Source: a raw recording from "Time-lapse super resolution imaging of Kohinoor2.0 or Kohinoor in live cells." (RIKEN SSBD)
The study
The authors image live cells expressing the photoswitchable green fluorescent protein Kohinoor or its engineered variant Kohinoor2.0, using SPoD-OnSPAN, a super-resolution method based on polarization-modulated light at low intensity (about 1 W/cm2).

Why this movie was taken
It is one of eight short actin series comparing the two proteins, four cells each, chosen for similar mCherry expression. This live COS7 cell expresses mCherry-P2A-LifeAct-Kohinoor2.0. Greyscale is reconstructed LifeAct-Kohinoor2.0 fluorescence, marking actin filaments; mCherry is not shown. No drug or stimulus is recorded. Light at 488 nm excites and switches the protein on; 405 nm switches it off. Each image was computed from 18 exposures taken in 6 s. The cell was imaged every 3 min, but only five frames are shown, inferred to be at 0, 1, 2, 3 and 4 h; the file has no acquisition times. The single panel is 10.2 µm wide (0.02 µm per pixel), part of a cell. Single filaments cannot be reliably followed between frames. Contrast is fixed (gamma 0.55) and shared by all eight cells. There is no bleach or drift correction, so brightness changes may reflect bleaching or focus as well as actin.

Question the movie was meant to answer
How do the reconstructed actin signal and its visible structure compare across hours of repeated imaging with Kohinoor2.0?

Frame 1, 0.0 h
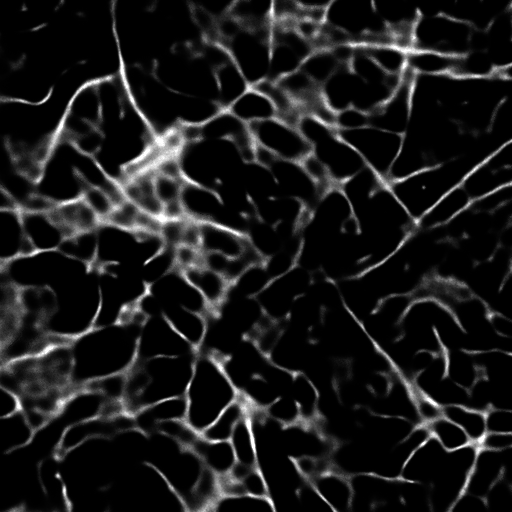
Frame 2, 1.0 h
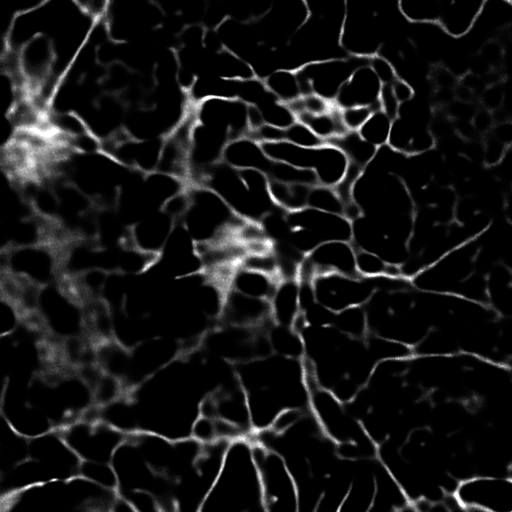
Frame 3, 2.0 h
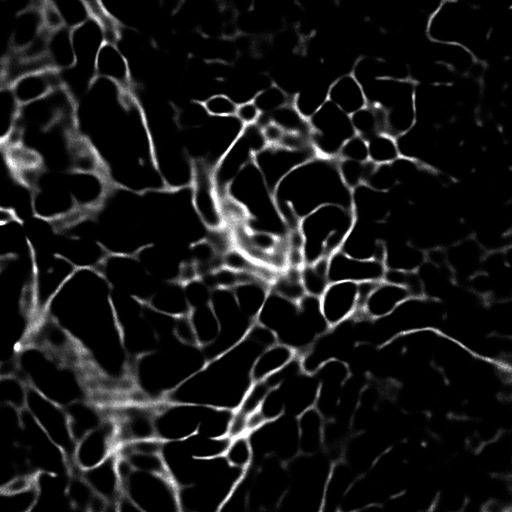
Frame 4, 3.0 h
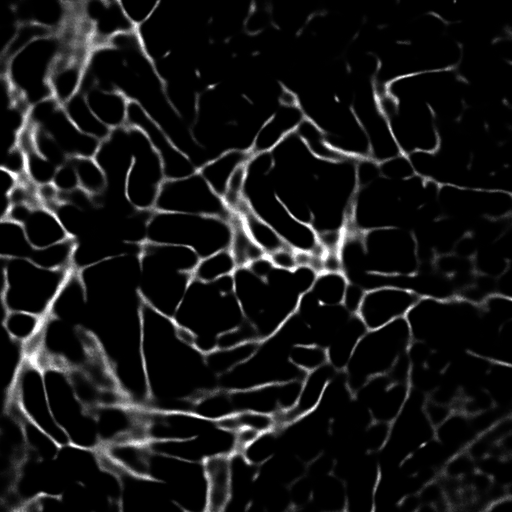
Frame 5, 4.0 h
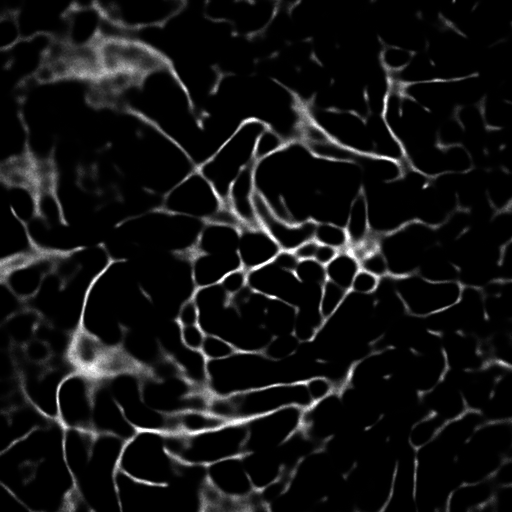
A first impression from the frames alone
The actin layout seems to gain hour-scale memory late in the recording. Frames: nothing at 0 h can be matched with confidence at 1 h and 1 to 2 h is only loosely related, but at 3 to 4 h the central crossing, mesh chain, sparse-side node and lower parallel strands have counterparts. Known: cortical actin in other cells renews in seconds to minutes, so retained layout implies kept sites or slowed turnover. Inference: the cortex settles after mounting, or repeated light or LifeAct (which competes with cofilin) gradually stabilises filaments. If so, the imaging tool would be changing what it measures. Only five frames, possible early drift, and inconsistent sister cells keep confidence low to moderate.

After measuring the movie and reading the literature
Actin layout better retained late in one cell
In this live cell the web of actin filaments kept almost none of its layout over the first hour but kept some coarse parts over the last two; 3 of 6 cells examined showed a clear rise of this kind, too few to establish a general trend, and the cause is untested.

The actin web beneath a cell membrane is constantly taken down and rebuilt. The first reader thought this COS7 cell's layout was lost in the first hour but partly kept in the last.

The tests that could name a cause could not be run: the full 3-min series, an unexposed or hourly-only control, a LifeAct dose series, and FRAP. What follows is about what is seen.

In this cell the difference is real. On masks of equal area, allowing small shifts and rotations, the hour-to-hour match is 0.15, 0.21, 0.34 and 0.27. Rotated or flipped copies give 0.13 to 0.16, leaving an excess of 0.02, 0.05, 0.20 and 0.13. Late matches sit within about 80 nm of no shift and remain when the centre is removed. The match peaks at 2-3 h, not in the last hour, and much fine structure is redrawn each time.

Of six cells, three rise clearly, one weakly and two not at all. One of the two that do not is a Kohinoor2.0 cell, the other carries the parent protein; the weak one has a fixed optical ring. On null-corrected scores the trend in the five other cells is not significant (p=0.11; 0.44 without the ring cell). My earlier p=0.047 used uncorrected scores. So I claim a rise in three cells, not a general one.

The processing could matter. Each frame is a computed reconstruction from 18 exposures, so faint structure may be lost, and five hourly excerpts cannot distinguish a gradual change from chance timing. Brightness, texture and fixed patterns do not produce the main result. An early shift of about a micrometre would have been recovered; a larger jump or a refocus at the first frame would not.

I favour settling, at about 40%: early motion subsides and coarse scaffolds stay. Cell 1 hints at an early displacement, but the peak is weak and frame 3 does not share it; cell 3 still moves while its match improves. Chance variation is next. Slow stabilisation by light or LifeAct is possible, but two cells on the same schedule show no rise.

The source paper prints these cells but discusses brightness and clarity. The nearest paper found less actin change at higher LifeAct expression. What remains unreported, as far as I found, is a rise within one recording, in 3 of 6 cells. The authors' 3-min frames could test it directly.

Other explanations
(a) Chance variation in short series, about 30%. For: on null-corrected values the rise gives p=0.064 over four Kohinoor2.0 cells, 0.048 over all six, 0.11 over the five non-main cells, 0.44 without the ring cell, 0.17 for the three other Kohinoor2.0 cells; with the first interval dropped 0.098, 0.061, 0.070, 0.40, 0.11. An earlier test on uncorrected values gave 0.03, 0.018 and 0.047; I now rely on the corrected one. Intervals share frames, so all are optimistic. Against: size of late excess within cells 1-3.
(b) Light and/or LifeAct stabilising actin, about 15%. For: 480 s of about 1 W/cm2; LifeAct lowers F-actin reorganisation with expression; blue light changes motility. Against: two of six cells on the same schedule with similar mCherry show no rise; LifeAct level is probably steady over 4 h (inference).
(c) Field jump or refocus near the first frame, about 12%. The narrower search recovers added shifts of 0.6-1.1 um and 6 deg in the late main pairs at full strength, so a jump of that size is not why 0-1 h fails; a larger jump or a focal change is not excluded. Z-drift compensation was fitted. It would not explain the 1-2 to 2-3 h rise.
(d) Fixed pattern, brightness or coarsening, under 5% in the main movie: high-frequency zero-shift correlation 0.013, equal-area masks, flat own-frame nulls. In cell 1 the fine-to-coarse power ratio falls 0.203 to 0.132, but its own nulls stay 0.13-0.14.

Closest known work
Nearest: PMC6397297 (opened, passages): higher LifeAct-TagGFP2 gives less frame-to-frame F-actin change, tied to reduced cofilin binding. Same: retention of actin layout as a readout. Differs: compares expression levels, not early against late in one recording. What is left as new is only the within-recording rise, seen in 3 of 6 cells. PMC8350982 (opened, passages): same cells; brightness and persistence of image, not layout. PMC5316839 (opened, passages): HeLa cortex patterns change over hours of adhesion; pattern type, not site retention. PMC5708734 (opened, passages): actin clusters as constantly remodelled mesh nodes. PMC8718804 (opened, passages): blue light alters PC3 motility. PMC7717565 (abstract only): LifeAct-F-actin structure.

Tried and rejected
Brightness and contrast, texture, fixed pattern, a single retained central patch, and early shift up to about 1 um with small rotation do not account for the main-movie rise. A general trend across cells: not supported once scores are null-corrected, although uncorrected scores had suggested it. A Kohinoor2.0-specific effect: not decidable with two Kohinoor cells. Wide shift/rotation search: low power. Omitted images 2 and 3 are not in the decoded data, so minute-scale retention early on was not testable.

